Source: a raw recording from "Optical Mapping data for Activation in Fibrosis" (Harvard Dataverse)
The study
Voltage-dye optical mapping of paced atria from 7 animals (3 control, 4 with a history of persistent atrial fibrillation), each paced from four sites, to record electrical activation.

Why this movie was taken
It is one recording of that set, not chosen for what it shows. It films the epicardium of the left atrial roof of an isolated, perfused goat heart (G19003) after at least 6 months of induced persistent atrial fibrillation; any arrhythmia was shocked away before pacing. Dye di-4-ANEPPS reports voltage; blebbistatin suppresses contraction. Pacing is from the 'top' (aortic side) electrode, which may not match the screen side: S1 every 500-600 ms, then one premature S2. Stimulus instants are not given; analysis windows from movie start are 0-194 ms (last S1 beat) and 244-344 ms (S2 beat; listed coupling 160 ms, unverified). Left: raw fluorescence. Right: -dF/F against the first 40 ms, black -0.5% to white 4.5%, brighter = depolarised, lightly smoothed. Field 17 x 17 mm, 85 µm per movie pixel. 500 frames, 1.98 ms each (6 camera frames averaged), covering 4.706-5.696 s of an 8 s recording. Dim areas are noisy; drift and motion are uncorrected; contrast is fixed.

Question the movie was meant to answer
When, where and in what pattern does the mapped tissue depolarise and recover around the last regular beat and the premature stimulus?

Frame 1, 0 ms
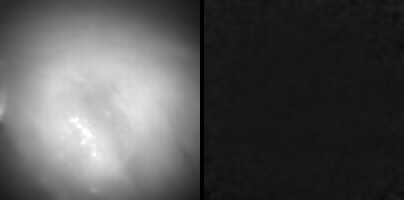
The left atrial roof is a thin sheet of atrial muscle, whose myocytes rest at a strongly negative potential held mainly by inward-rectifier potassium current. Once paced, a myocyte fires as sodium channels open, and gap junctions pass the current to its neighbours, so activation travels as a wave, generally faster along fibres than across them. Calcium current briefly sustains the depolarisation, then potassium currents repolarise the cell and its sodium channels recover. In other work, months of atrial fibrillation shorten the atrial action potential and refractory period, while fibrosis can separate muscle bundles and make conduction slow or uneven. The regular S1 beat tests how this remodelled sheet conducts after a long rest; the premature S2 tests it when some cells may still be recovering.

The muscle now appears to be in diastole, between beats: the di-4-ANEPPS signal is uniformly low across the roof, with no depolarised region or wavefront, in the close-up as well. Because the signal is measured against these first 40 ms, the flatness shows that no part departs from its baseline, not what the absolute membrane potential is. Raw fluorescence shows dye and illumination across the epicardium, and its uneven brightness does not map voltage.

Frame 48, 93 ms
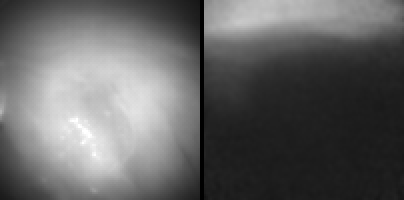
The last S1 beat is now entering the roof: myocytes along one border have fired, while most of the sheet is still at rest. The muscle stays at baseline through 61 ms. A faint di-4-ANEPPS rise then spans the border strip at 77 ms, and by 93 ms this strip, about 3 mm deep, is strongly depolarised. It rises across almost the full width with no single origin in view, so a broad front probably arrives from a site outside the field. That fits the aortic-side electrode, though the border's orientation is unconfirmed.

Sodium current in the fired cells should now be charging their resting neighbours through gap junctions. The strip brightens more than its edge advances, which hints at slow conduction across this boundary, perhaps across fibres or scar. At one end, a weaker signal reaches several millimetres further. This may be early upstroke in a faster path, or activation in deeper muscle blended into the surface signal.

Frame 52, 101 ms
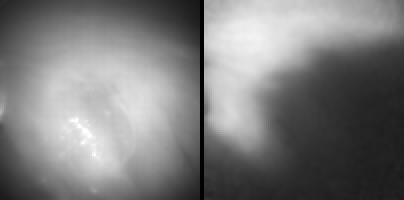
The S1 wave has broken out of the border strip at one side and is running deep into the roof, while the rest of its front barely moves. The faint extension seen at 93 ms was early depolarisation: myocytes along that side reach a strong di-4-ANEPPS signal by 101 ms, and the activated tongue now ends about 13 mm from the border. Along its oblique line the tongue lengthens by more than 5 mm in the last 6 ms, an apparent 0.9 m/s. At the opposite side the front gains only about 0.5-1 mm in 8 ms, so slow conduction persists there while the tongue escapes.

Fibres aligned with the tongue probably carry current quickly, whereas crossing fibres or scar may delay the other side. However, several millimetres of the tongue brighten almost together, so a deeper bundle could instead be activating the surface from below. The remaining roof is still largely at rest, with only a faint rise next to the front, perhaps early or deeper depolarisation or scattered light.

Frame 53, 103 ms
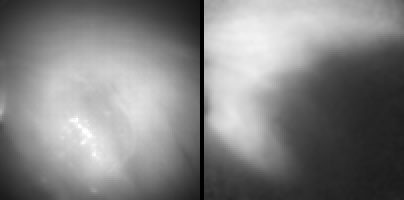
The S1 wave keeps running along the tongue, and myocytes ahead of its tip fire along the same oblique line: the strong di-4-ANEPPS signal extends about 1.5-2 mm in 2 ms. That is an apparent 0.7-1 m/s, matching the roughly 0.9 m/s of the preceding few milliseconds, so the wave keeps a steady pace along this path. The speed would suit conduction along well-coupled, aligned fibres, but a deeper bundle reaching the surface obliquely could exaggerate it.

The two flanks differ. On the outer side, tissue in the adjacent corner stays near rest behind an edge that hardly shifts, so current spreads poorly sideways there, perhaps across fibres or scar. On the inner side, myocytes in the notch between tongue and border strip brighten to an intermediate level, strengthening the idea that the faint rise there was real depolarisation, probably an early upstroke or activation at mixed depths. The front at the opposite end of the strip barely moves, and the roof beyond remains at rest.

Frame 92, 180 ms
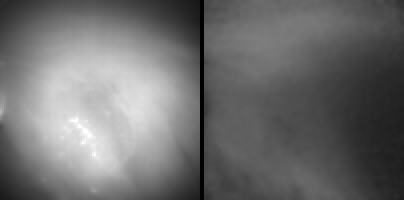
The S1 wave has finished crossing the responsive muscle, which is now repolarising. By 115 ms the fast tongue has left the field, the notch has filled and the outer corner has risen partway. Activation then stops at a nearly straight edge: the last 5 mm or so stays near baseline through 180 ms. Fat, which lies on parts of the human left atrial roof [PMC11993803], scar or non-muscle tissue could explain this, as could conduction block; one beat cannot separate them.

The notch peaks near 2%, against about 3% or more in the tongue, so thinner or partly covered muscle, or blended depths, probably contributes.

The di-4-ANEPPS signal declines steadily without a clear plateau, falling to half about 73-95 ms after local firing. Potassium currents probably outweigh calcium current early. Other work finds short action potentials in fibrillation-remodelled atria, but one control atrium of this set reaches half-recovery in 66-74 ms and another in 93-125 ms, so this shape alone does not show remodelling. The strip fired first but its middle remains brightest and half-recovers later from its own firing than the fast path does, which hints at a longer action potential there.

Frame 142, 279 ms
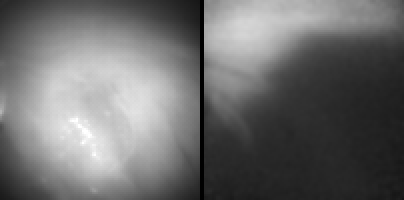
The roof has recovered from S1 and is now conducting the premature S2 wave. The inner border strip and the tongue's far end repolarise last, still slightly above baseline at 232 ms. Because most of the sheet returns close to baseline, drift is a weaker explanation for the uneven recovery noted earlier.

S2 enters first at the end of the border opposite the fast side, from about 237-241 ms, some 161-164 ms after S1 fired that end and close to the listed coupling. The fast-side end rises only near 250 ms, so S2 probably arrives more obliquely than S1. It is only about 2 mm deep by 263 ms: the opposite half of the strip is crossed at roughly 0.1-0.15 m/s, about half the S1 speed, while the fast-side part, reached later, conducts about as before. Incompletely recovered sodium channels probably slow the part that is reached earliest.

By 279 ms the wave has again escaped along the fast side, with dimmer fingers about 12 mm from the border, while the opposite side has barely moved. The fingers suggest activation splitting along separate muscle bundles, perhaps divided by fibrosis, though weak upstrokes or deeper activation could also explain their dimness.

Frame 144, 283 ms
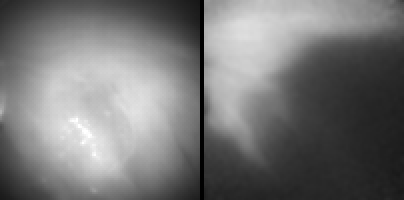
The S2 wave is running as quickly along the oblique path as S1 did, so the premature beat's delay builds up near the border. The main finger gains about 3-4 mm in 4 ms, and over its course from 277 ms it averages about 0.9 m/s, matching S1, although a blurred edge makes this rough. The S1-S2 interval is about 162 ms where S2 first enters the border, 173-175 ms at the border's fast-side end and 180-184 ms along the oblique path. That delay gives myocytes ahead about 20 ms more to recover, and much of this path also repolarised early, so their sodium channels are probably more available.

The fingers brighten and the gap between them fills to an intermediate di-4-ANEPPS level, so their dimness at 279 ms was at least partly early upstroke. They may be closely coupled bundles activated at slightly different times, rather than strands isolated by fibrosis. The opposite front still creeps, while the outer corner stays near rest.

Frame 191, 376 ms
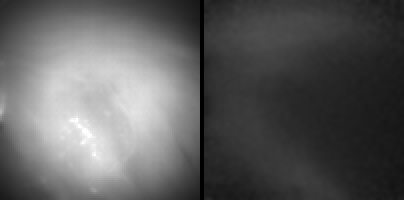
The S2 wave has completed its run, and the roof is repolarising again with no re-excitation in this field by 376 ms. By 299 ms the fast path is depolarised to the field edge and the outer corner has risen only partway, then the di-4-ANEPPS signal falls to about half by 345-352 ms without a plateau.

S2 depolarises the notch far less than S1 did: its signal peaks near 1.25% instead of 2.1%, and the edge of the strongly depolarised muscle lies about 3 mm nearer the fast side. Part of the muscle that answered the long-rested beat has therefore probably failed, or fired weakly, on the premature one, which points to incomplete recovery or rate-dependent block there. The last few millimetres beyond stay low after both beats, favouring a fixed cause such as fat, scar or missing muscle for that zone alone.

By 376 ms a faint signal remains in the strip and the far end of the tongue. The tongue's end fired last, but the strip fired much earlier, so its action potential is probably longer. Prematurity also shortens repolarisation over most of the muscle: half-recovery takes about 10-15 ms less than after S1 in most of the strip and 8-20 ms less along the fast path, with little change at the strip's fast-side end.

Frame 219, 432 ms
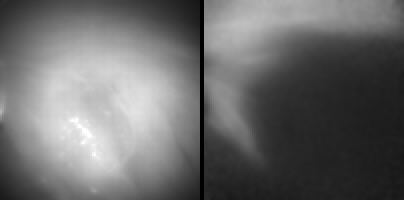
A third wave is now entering the roof, about 168 ms after S2's first rise at the border and before the next regular S1 would be expected. The muscle has almost recovered by 404 ms. By 414 ms myocytes at the fast-side end of the border strip have fired, and activation then sweeps along the strip to the opposite end by 422 ms. S1 rose along nearly the whole border at once and S2 started at the opposite end, so this sweep runs in the reverse direction and implies a different approach. Re-entry outside the field or an ectopic beat is plausible, although an unlisted stimulus remains possible.

By 432 ms the wave reaches about 14 mm deep along the fast path, within about 25 ms of entry and sooner than S2. It may reach the fast side without crossing the slow strip: the finger appears as an isolated line while a dimmer gap separates it from the strip, so it may be fed from beyond the field edge or from deeper muscle. The opposite front again lags near 3 mm. The fast path is now firing only about 150 ms after S2 passed, against about 183 ms between S1 and S2, so its myocytes have had less time to recover.

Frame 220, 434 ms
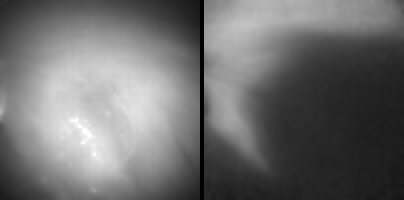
The third wave is still running along the fast path, and myocytes behind its tip are completing their upstroke. The finger's di-4-ANEPPS signal strengthens along most of its length, while its tip gains about 1 mm in 2 ms. Over its run so far the tip averages about 0.6 m/s, slower than the roughly 0.9 m/s of S1 and S2. These myocytes last fired about 150 ms earlier, so sodium channels that have not fully recovered probably slow the wave, although a different angle of approach could also change the apparent speed.

The gap between strip and finger also brightens, so its dimness at 432 ms was at least partly a later upstroke, not permanent separation. Current probably reaches it from the strip, the finger or both. Because the finger was depolarised first, entry from beyond the field or from deeper muscle remains possible.

The wave again meets a sharp outer flank, with the corner near rest, while the inner notch only begins to rise and the opposite front hardly moves. The outer flank recurs despite the different approach, favouring fixed fibre layout or scar there.

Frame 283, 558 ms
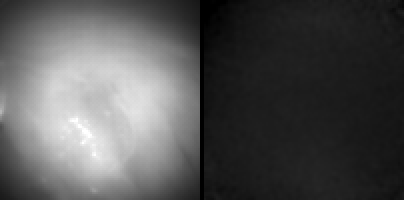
The third wave has spent itself, and the roof is back near rest with no fourth wave entering by 558 ms. By 455 ms myocytes along the fast path are depolarised to the field edge, while the outer corner rises only partway and the far side stays near baseline. The notch responds more than it did to S2: it peaks near 1.5%, against 1.25%, and the strongly depolarised area extends about 1 mm further, though still short of S1. Yet this muscle had a shorter interval, about 156 ms against 180 ms. That is hard to explain if every cell fired on S2, and fits some of the notch's muscle having missed S2 and so rested longer. If the third beat was re-entry, a circuit with the same 160-170 ms interval would return only after about 570 ms, so this quiet does not yet exclude it.

Repolarisation then proceeds without a plateau. The border strip is 80% recovered about 105 ms after firing, against about 125 ms after S1, probably because calcium current recovered incompletely or potassium current persisted after two closely spaced beats. The strip and the finger's far end now fade together, because the far end fired later; counted from its own firing the strip still takes longer, about 105 ms against 83-87 ms. Baseline drift is small but could affect the last traces.

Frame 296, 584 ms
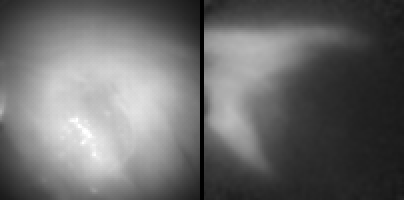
A fourth wave has entered the roof by a new route. Muscle is still at rest at 566 ms; by 570 ms a faint di-4-ANEPPS rise spans about 5-6 mm inward from the fast-side edge, about 5 mm from the paced border. Its earliest part lies some 2 mm inside the field, and the whole patch then rises within about 2 ms. Spread along the surface would need more than 2-3 m/s, so deeper muscle probably breaks through here; in goats, months of fibrillation bring fibrosis to the outer atrial wall with impaired transverse conduction, and in a human atrial model such fibrosis promotes breakthrough [PMC7047215].

From this patch activation moves back toward the border, about 2 mm between 576 and 584 ms, or 0.25 m/s, with the outermost strip still near rest. The wave now crosses this muscle in reverse at about its S1 speed, which favours fixed slow coupling over refractoriness alone. Two arms run faster, one along the strip and one down the usual oblique finger at about 0.7 m/s, with the corner still near rest.

The interval of about 162 ms since the third wave's entry resembles the previous one, which makes re-entry more plausible. A repetitive focus remains possible, and a regular S1 is less likely given the different entry.

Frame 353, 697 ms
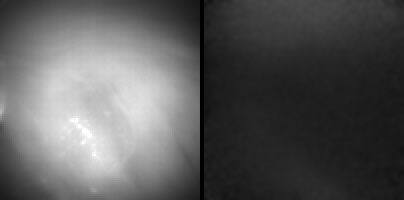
The fourth wave has finished crossing the roof, and the muscle has nearly recovered with no fifth wave in view. The reverse crossing reaches the paced border by about 592 ms, at roughly 0.25 m/s, and by 602 ms myocytes in the outer strip, still resting at 584 ms, have fired. By then the strip is active nearly to its opposite end, and the finger reaches the field edge.

The notch responds weakly again, peaking near 1.0% against 1.5% on the third beat, and the strongly depolarised area draws back by about 1-1.5 mm. Responses have now run high, low, higher, low since S1, while the finger's amplitude hardly changes. Part of the notch's muscle may therefore fire only on alternate beats, although alternating action-potential strength or a different angle of activation could contribute. The far side stays low and the outer corner again rises only partway.

The di-4-ANEPPS signal then falls without a plateau. By 642 ms the strip is clearly brighter than the finger and at 697 ms it keeps a faint signal. Counted from local firing, the strip takes 109-115 ms to recover by 80%, against about 90 ms along the finger, which supports a longer action potential there.

At the recent interval, another wave would be due near 725-740 ms, so this quiet does not show that the rhythm has stopped.

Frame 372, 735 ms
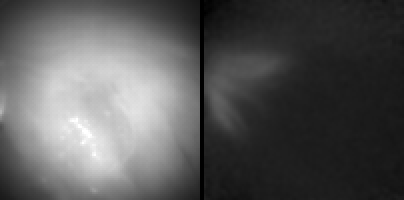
A fifth wave has entered the roof, almost on the schedule set by the earlier beats, so the rapid rhythm is continuing. The last faint di-4-ANEPPS signal in the border strip has nearly faded by 723 ms and the fast-side muscle is at rest at 729 ms. By 735 ms myocytes are depolarising from the fast-side edge, about 162 ms after the fourth wave's first rise. The entry has shifted: the earliest muscle lies right at the field edge and about 2.5-3 mm further from the paced border than on the fourth beat. A similar interval with a moving exit fits re-entry whose wave emerges at slightly different points, but a regularly firing focus with varying exit would look the same.

Activation fans into two main arms, about 7 mm along the strip and 5-6 mm down the oblique path, with a dimmer branch between. Bundles diverging from a common entry could produce this. Reaching 7 mm within 6 ms would need over 1 m/s at the surface, and the signal is still weak, so deeper muscle probably lights part of the fan nearly together. The outer border strip and corner remain at rest, consistent with another slow crossing to come.

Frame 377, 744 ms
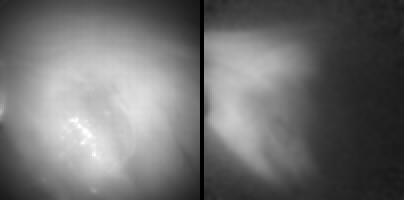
The fifth wave is spreading from its side entry through the same two main routes as the fourth, which fits a driver that keeps returning to this flank. The oblique finger advances at about 0.8 m/s, nearer to S1 and S2 than to the third and fourth beats' roughly 0.65-0.7 m/s; a slightly longer local interval, about 158 ms instead of 148 ms, may have let sodium channels recover further. The strip arm stays blunt and gains only about 2 mm while its di-4-ANEPPS signal rises severalfold. Conduction faster than 1 m/s is therefore a poor explanation for its initial reach; near-simultaneous activation from deeper muscle fits better.

The predicted reverse crossing has begun: myocytes toward the paced border fire as the edge advances at roughly 0.2-0.35 m/s, with the outermost 2 mm still close to rest.

Between the arms, the notch rises broadly from 741 ms and by 744 ms already exceeds the peak it reached on the fourth beat, so more of its muscle is responding again. The middle branch lengthens into a weaker finger beside the main one. The outer corner again lags behind a sharp flank, and the far side stays low.

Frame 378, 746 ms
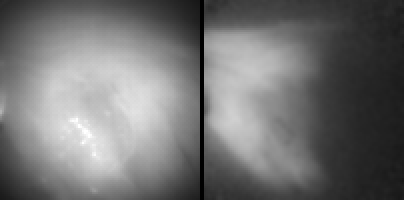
The fifth wave is still running down the oblique path, and myocytes in the middle branch are completing their upstroke. This finger's di-4-ANEPPS signal strengthens over several millimetres at once, while its tip gains roughly 1 mm in 2 ms. It now nearly matches the main finger near its tip, so its weakness at 744 ms was largely timing rather than poor excitability. The gap between the two is also filling, which fits coupled bundles firing slightly apart, although deeper activation could blend them too.

The sharper dim line beside the notch overlies the glare in raw fluorescence, which dilutes -dF/F, so it is probably not a bundle boundary.

Across the steep outer flank the corner lags again, and the reverse crossing toward the paced border gains less than half a millimetre, as expected if sideways coupling is weak there.

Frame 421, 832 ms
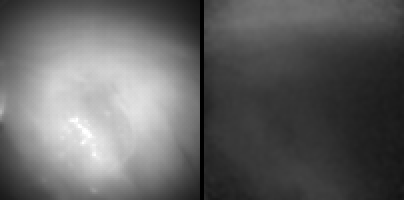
The fifth wave has finished crossing the responsive muscle, and the roof is repolarising. By 760 ms myocytes in the outer border strip on the fast side have fired, so the reverse crossing covered the last 2 mm or so within 14 ms. Further along, the strip's inner edge leads: it depolarises almost to the opposite end by 760 ms, while muscle outside it is still dim and fills by 774 ms. Activation therefore probably runs along the strip more readily than across it, which suggests fibres lying lengthwise.

The oblique finger reaches the field edge, and the notch peaks near 1.6%, well above the fourth beat's 1.0%, with the strongly depolarised area reaching about 2 mm further. The notch has now alternated over five beats, strong on the odd ones and weak on the even ones, while the finger stays nearly constant. Rate-dependent block or alternans in part of the muscle there is plausible. The outer corner rises only partway and the far side stays low, as before.

The di-4-ANEPPS signal then falls without a plateau, faintest by 832 ms near the side entry and lingering in the strip. Much of the strip fired late, but counted from local firing it still takes 103-109 ms to recover by 80%, against 95-97 ms along the fast path. No sixth wave has entered, but at the recent interval none is due until about 885-905 ms.

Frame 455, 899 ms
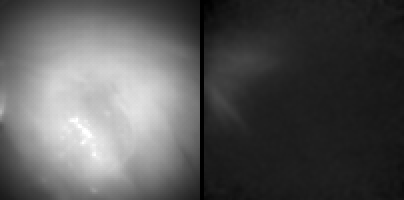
A sixth wave has entered the roof inside the predicted window, so the driver is still firing the sheet regularly. It rises between about 895 and 899 ms, some 166 ms after the fifth wave's onset. As before, myocytes depolarise from the fast-side edge, with one arm about 6.5 mm along the strip and another 5-6 mm down the oblique path. The entry lies close to the fifth wave's and further from the paced border than the fourth's. Three successive waves from this flank favour re-entry or a focus outside the field or beneath it over wandering wavelets. The rhythm is not perfectly stable, because the interval on the fast path has lengthened from about 148 to 158 and now 166 ms.

Before this entry, muscle near the side edge reaches baseline by about 865 ms and the strip is close to it by 877-887 ms. The entry site thus rests some 20-30 ms before firing again, probably an excitable gap, although di-4-ANEPPS cannot show sodium-channel recovery. The edge dips slightly below baseline at 887 ms, more likely drift than hyperpolarisation.

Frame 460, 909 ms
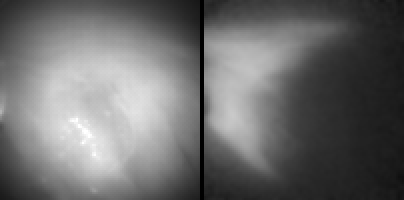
The sixth wave is spreading through the same two routes, so the driver's repeated entry again leads to a broadly repeated pattern inside the roof. The oblique finger advances about 7 mm in 10 ms, roughly 0.7 m/s, somewhat slower than the fifth beat's 0.8 m/s. Myocytes between the two arms complete their upstroke by about 905 ms and the dim lines fade, which again fits coupled bundles firing slightly apart.

The strip arm now tapers to a tip about 13 mm along, from 6-7 mm at 899 ms. Most of that gain comes in the first 4-6 ms, so the apparent speed falls from near 1 m/s to about 0.4 m/s, perhaps as deeper or already rising muscle first emerges at the surface. The fifth wave kept a blunt arm here and the fourth a tapered one, so successive beats differ.

Toward the paced border activation advances at roughly 0.35 m/s, about half the finger's speed, supporting lengthwise fibres with poorer sideways conduction. The notch starts to rise but stays well below its level at the same stage of the fifth beat, while the corner lags and the far side stays low.

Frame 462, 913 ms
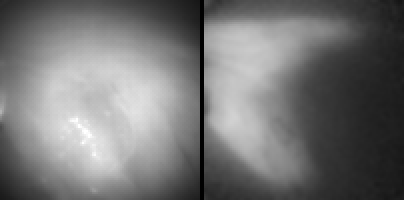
The sixth wave now fires the muscle alongside the main finger, as the fifth did, so the oblique tongue thickens more than it lengthens. Myocytes on its inner side brighten together over about 3 mm within 4 ms, first as a weak patch beside the tip at 911 ms. As sideways spread from the main finger this would need roughly 0.7 m/s, implausible for the poor lateral coupling inferred elsewhere. A parallel bundle activated lengthwise slightly later, or deeper muscle surfacing, fits better. The dim streak within it overlies the glare and probably marks no septum.

Along the paced border the reverse crossing is still under way: muscle 2 mm inside the border has passed half its upstroke since 909 ms, but the outermost millimetre on the fast side has reached only about a third to nearly half of its usual di-4-ANEPPS signal. The strip arm's tip slows to about 1 mm in 4 ms. The notch reaches about 1.0%, behind the fifth beat's 1.4% at the same stage, so less of its muscle is responding. The corner lags behind the same sharp flank.

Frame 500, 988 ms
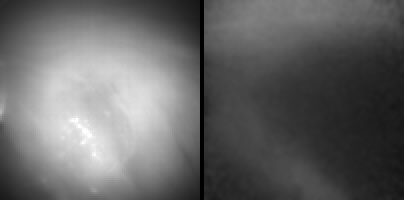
The sixth wave has finished crossing the responsive muscle, and the roof is repolarising as the recording ends. By 925 ms the finger is depolarised to the field edge, and the strip's inner part is active almost to its opposite end. That arm gains about 3 mm in 12 ms, a rough 0.25 m/s, so conduction keeps slowing along it. Myocytes in the outer strip at that end fill only by 939 ms, again after the inner part, which supports easier conduction along the strip than across it.

The notch peaks near 1.15%, below the fifth beat's 1.6%, and the strongly depolarised area draws back by about 1-1.5 mm. All six beats therefore fit a strong-weak alternation there, while the finger's amplitude barely alternates. Part of this muscle may conduct only every second beat, though strength alternans or changing wave angle is possible. The corner rises only partway and the far side stays low.

The di-4-ANEPPS signal then falls without a plateau. The finger is at half its peak about 63-67 ms after firing, whereas the strip's fast-side end is still above half 75 ms after firing. Late activation alone does not explain the strip's lingering signal, so a longer action potential there remains likely.

At the recent interval, a seventh wave would be due near 1055-1065 ms, beyond this movie, so neither persistence nor termination of the rhythm is established.

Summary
Atrial myocytes pass depolarisation through gap junctions, then repolarise and recover, so each beat crosses the left atrial roof as a wave. The last S1 beat rose along one border at about 77 ms, crossed the border strip at roughly 0.25 m/s, ran down an oblique path at an apparent 0.9 m/s, and left the field by 115 ms. The di-4-ANEPPS signal then fell without a plateau, and the roof was close to baseline by about 230 ms.

S2 entered the same border from about 237-241 ms, first at the end opposite the fast side, then used the same fast path. Four unexpected waves followed, first rising near 405, 568, 730 and 896 ms. The first swept along the strip from its fast-side end. The next three rose at the fast-side flank and crossed the outer strip in reverse. A lagging outer corner and a low far side recurred on every beat and suggest fixed structure. The notch did not behave as fixed: its signal alternated, strong on odd beats and weak on even ones. Re-entry or a repetitive focus outside or beneath the field is probable.

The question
The movie answers this partly. Activation order is clear: S1 fires the border strip (77-93 ms), the oblique path (93-115 ms), the notch and, weakly, the outer corner. S2 repeats this from about 237 to 299 ms, but the S1-S2 interval grows from about 162 ms where S2 enters to 180-184 ms along the oblique path. That delay arises at the border, where S2 crosses part of the strip at half the S1 speed (263, 279 and 283 ms). S2 also activates the notch only about half as strongly as S1. Half-recovery takes about 73-95 ms from local firing after S1 and is shorter after S2 over most of the muscle, with the strip consistently slowest. Stimulus latency, fibre direction and depth are unknown, blur limits velocities, and drift limits late repolarisation timing. Whether the far side contains muscle remains open.

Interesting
First, S2 is followed by four waves whose first rises are 162-168 ms apart. On the fast path the interval starts near 150 ms and lengthens to 166 ms, and the entry site shifts by 2.5-3 mm between the fourth and fifth beats. Premature-beat-induced re-entry is plausible. I am confident of the repetition, but not of the mechanism: a focus or unlisted stimuli could fit. It is not specific to fibrillation history, because one control atrium (G19008) also beats about every 120 ms after its premature beat, while another (G19011) shows no further beat. The stimulus log, wider two-sided mapping and entrainment pacing would test this.

Second, the notch peaks at about 2.1, 1.25, 1.5, 1.0, 1.6 and 1.15% over the six beats, while the neighbouring finger hardly alternates. It responds more to the third beat than to S2 despite a shorter interval, as expected if some muscle missed S2 and rested. Rate-dependent two-to-one block is my leading guess; strength alternans or wave angle could also fit. I am confident of the alternation, and low to moderate on the cause. Stepwise pacing at 150-250 ms intervals with simultaneous endocardial mapping would test it.

Third, the outer strip on the fast side conducts slowly in both directions, about 0.2-0.4 m/s, against 0.65-0.9 m/s along the oblique path, and some 5 mm patches rise within about 2 ms. Lengthwise fibres or fibrous separation, with deeper bundles breaking through, could explain this. Goats after six months of fibrillation show fibrosis in the outer atrial wall with impaired transverse conduction [PMC7047215], but histology is missing here. I am moderately confident of fixed anisotropy. Pacing from several sites, intramural electrodes and registered histology for fibres, collagen and connexins would separate the causes.

